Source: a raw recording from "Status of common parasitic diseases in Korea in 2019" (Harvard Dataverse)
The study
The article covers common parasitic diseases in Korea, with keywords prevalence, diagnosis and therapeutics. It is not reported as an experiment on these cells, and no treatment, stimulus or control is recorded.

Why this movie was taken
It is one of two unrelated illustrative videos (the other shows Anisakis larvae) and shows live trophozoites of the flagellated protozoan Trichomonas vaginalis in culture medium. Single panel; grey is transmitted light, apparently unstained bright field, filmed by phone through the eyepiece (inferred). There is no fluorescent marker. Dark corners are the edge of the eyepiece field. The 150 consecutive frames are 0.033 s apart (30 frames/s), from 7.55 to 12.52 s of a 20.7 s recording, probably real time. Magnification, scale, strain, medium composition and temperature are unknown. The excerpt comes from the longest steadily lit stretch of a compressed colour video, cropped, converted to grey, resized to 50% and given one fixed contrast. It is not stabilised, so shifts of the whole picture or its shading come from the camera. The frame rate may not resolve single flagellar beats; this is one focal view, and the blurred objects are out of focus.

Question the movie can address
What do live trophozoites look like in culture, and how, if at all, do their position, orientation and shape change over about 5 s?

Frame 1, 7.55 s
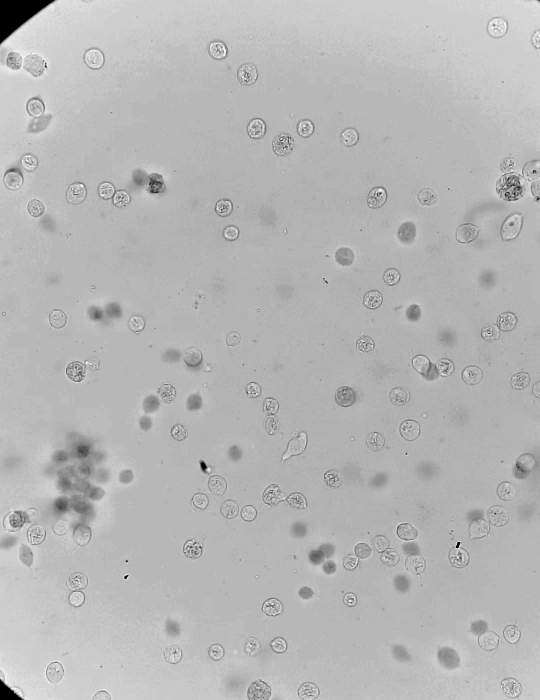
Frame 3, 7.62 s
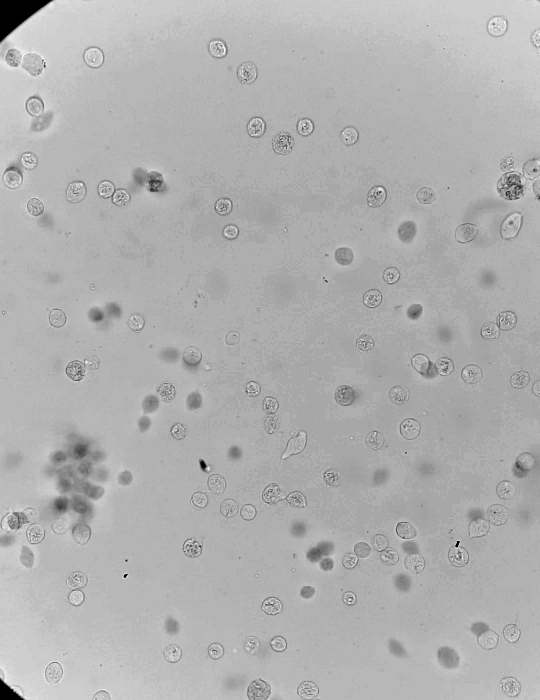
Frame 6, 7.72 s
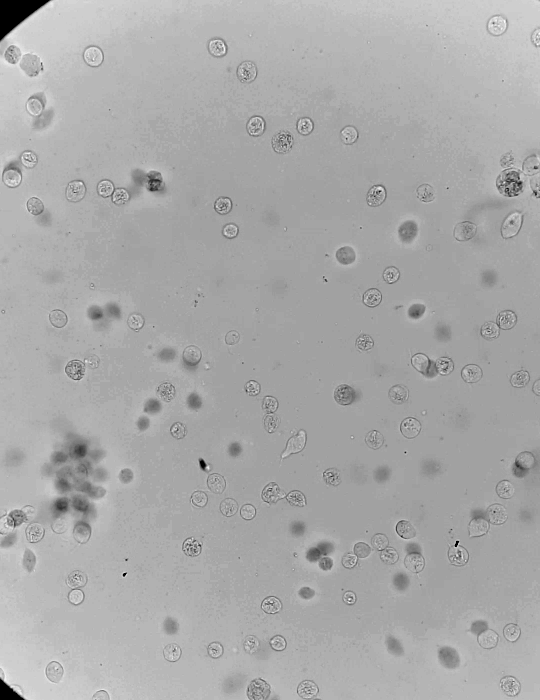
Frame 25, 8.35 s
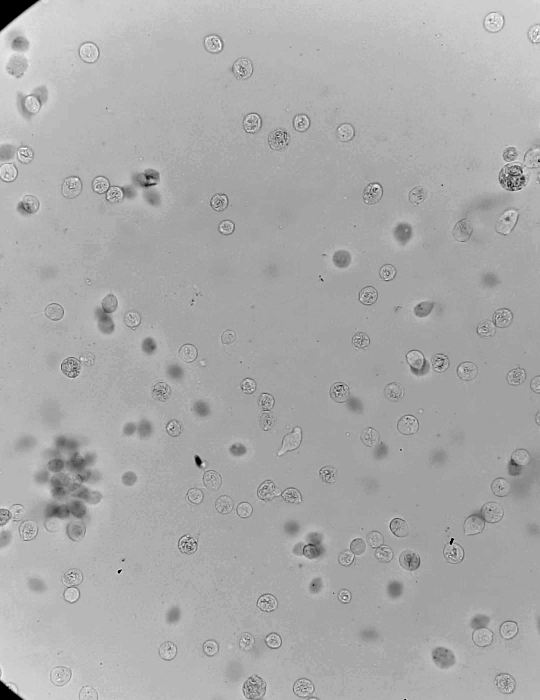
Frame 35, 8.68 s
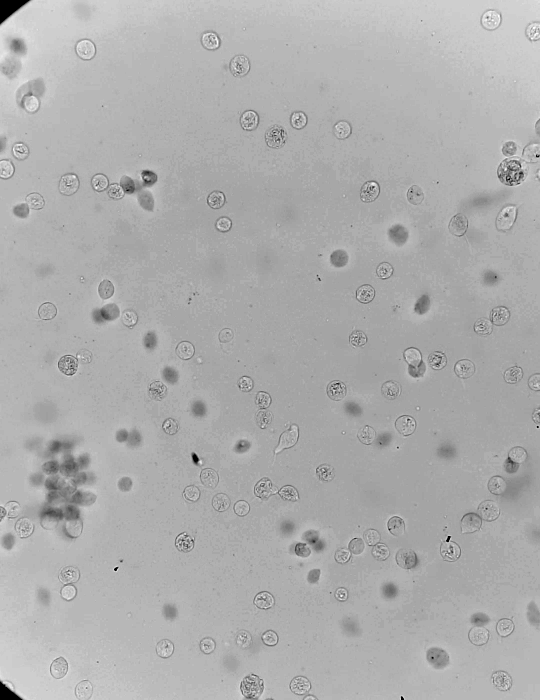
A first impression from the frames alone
The clump may roll as a three-dimensional body rather than only rearranging its members. Seen: at 7.55 s the clump is a tall column with blurred cells at its upper end and sharper, clearer cells at its lower edge. By 12.09-12.52 s it is compact, a cell at its upper edge is sharp and granular, and its lower-left mass is strongly blurred. The focus order from end to end has roughly reversed while nearby settled cells stay sharp. Inference: a cohesive aggregate tipping or rolling as it moves would produce the shape change, the apparent bunching and the focus swap together, with little slipping between cells. This revises the notes, which attributed the changes to loose adhesions. The turning force could be uncoordinated beating by members, a shearing flow or sinking.

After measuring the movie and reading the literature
A drifting Trichomonas clump may tip over
In one clump of Trichomonas cells drifting across the view, trailing cells came into focus (10 of 11 tracked) while leading cells blurred (5 of 5), as if the clump tilted, though its cells also slip past each other.

Trichomonas vaginalis can form fragile floating clusters (PMC10747464). Does the one large clump here turn as a body, or do its members only reshuffle?

The tests needed were member tracking, sharpness per member, and a rigid-rotation fit against shuffled data; all were run. Two came out partly against the claim. A rigid turn fits no better than shuffled tracks in the first two windows (44 and 35 of 100 shuffles as good), and even where it fits best its error is about twice that of a simulated rigid clump. A direct depth measurement and any test of the cause are impossible with this clip.

What is seen: over 5 s the clump shortens and rounds up while moving about 54 px. Of 11 tracked cells behind its centre, 10 sharpen; of 5 ahead, 5 blur. The trend keeps its sign in all four sub-windows but is significant in two, and several cells go against it for part of the time. The late sharp cell at the upper edge is a true clump member. The crisp cells at the lower edge at the start are mostly settled cells the clump overruns, so part of the first observation was mistaken.

From about f47 onward, in-plane tracks alone favour a body rotation: 3, 2 and 1 of 100 shuffles do as well in three overlapping windows. The largest fitted component is mostly a turn about the long axis, not an end-over-end tip. I read this as partial tilting with slip, about 60%.

Travel looks largely passive (about 75%, inferred): of 41 tracks outside the clump, 21 are slow; of 20 moving, 14 head within 45 degrees of the clump's direction and 6 do not. The tracks include live swimmers, and only one moving particle looks like debris, so a current is not proven. The sense of tilt is opposite to forward rolling in wall shear if blurred cells lie away from the surface, which is inferred.

Could the imaging have made it? This is one focal plane, compressed, halved in size, and excerpted. A tilted clump sinking through focus, or overlap in a thickening clump, could give part of the focus trend; the first is left at about 20%. Camera shift or a global focus change cannot make the two ends change oppositely.

Nothing in the dataset record reports this; the article was not found to read. Choanoflagellate colonies turn by uncoordinated flagella (PMC7616083), so the idea is known; what is left as new is a single live trichomonad clump that may tilt. Fast z-stacks of several clumps would decide it.

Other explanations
1) Rearrangement of loosely attached members without body rotation: about 20% as main cause. For: early windows no better than permutations, large residual, known fragility. Against: ordered focus trend, later windows. 2) Sinking or vertical drift of an already tilted clump through the focal plane: about 20%. For: id13 passes through a ring-like look before fading; other free cells change focus; settled cell A softens late. Against: the five tracked front members stay darker than background throughout (id13 -62 to -27, id8 -70 to -34, no inversion) and settled cells mark a surface; weak, because fading could be either side of focus. 3) Forward rolling in wall shear: about 5%; predicts the opposite sense if blurred dark cells lie away from the surface (inferred). 4) Overlap in a thickening clump lowering fine detail: a contributor, not excluded for id19, id23, id7. 5) Separate settled cell at the end: excluded for id24. 6) Camera shift or global focus: not able to make opposite trends at the two ends. 7) Tracking slips: ids 1, 4 and 20 slipped and were cut; the trend survives leaving out any one track.

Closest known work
Nearest opened: PMC10747464 (passages read): T. vaginalis clusters float in culture, have no interdigitations and are fragile. Same organism and structure; no motion of live clumps in the passages read. PMC7616083 (passages read): colonies of choanoflagellates turn through the summed torque of uncorrelated flagella; different organism, matrix-bound colony, active swimming. PMC10270686 (passages read): cytonemes connect parasites in clumps; no clump rotation in the passages read. PMC12687593 (abstract opening only): simulated platelet aggregates in flow. Left as new: only a live, possibly tilting, drifting trichomonad clump, n = 1.

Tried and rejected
The first permutation result, 0 of 100, used fewer optimiser starts for the shuffled data than for the real data; redone with equal starts it is 2 of 100. Rigid fits in f1-61 and f31-75 failed to separate from permutations. Depth-sharpness correlation: weak and inconsistent. Whole-field similarity stabilisation: contaminated by drifting cells. Dark specks as reference: shift about 10 px against settled cells. A check stopped with an error after its main output; a check printed five of eight planned tests and the other three were run in a check. True depth, scale, shear profile and flagellar torque cannot be measured here. Literature searches on clumps, motility, tumbling and colonies found no live rotating trichomonad clump.

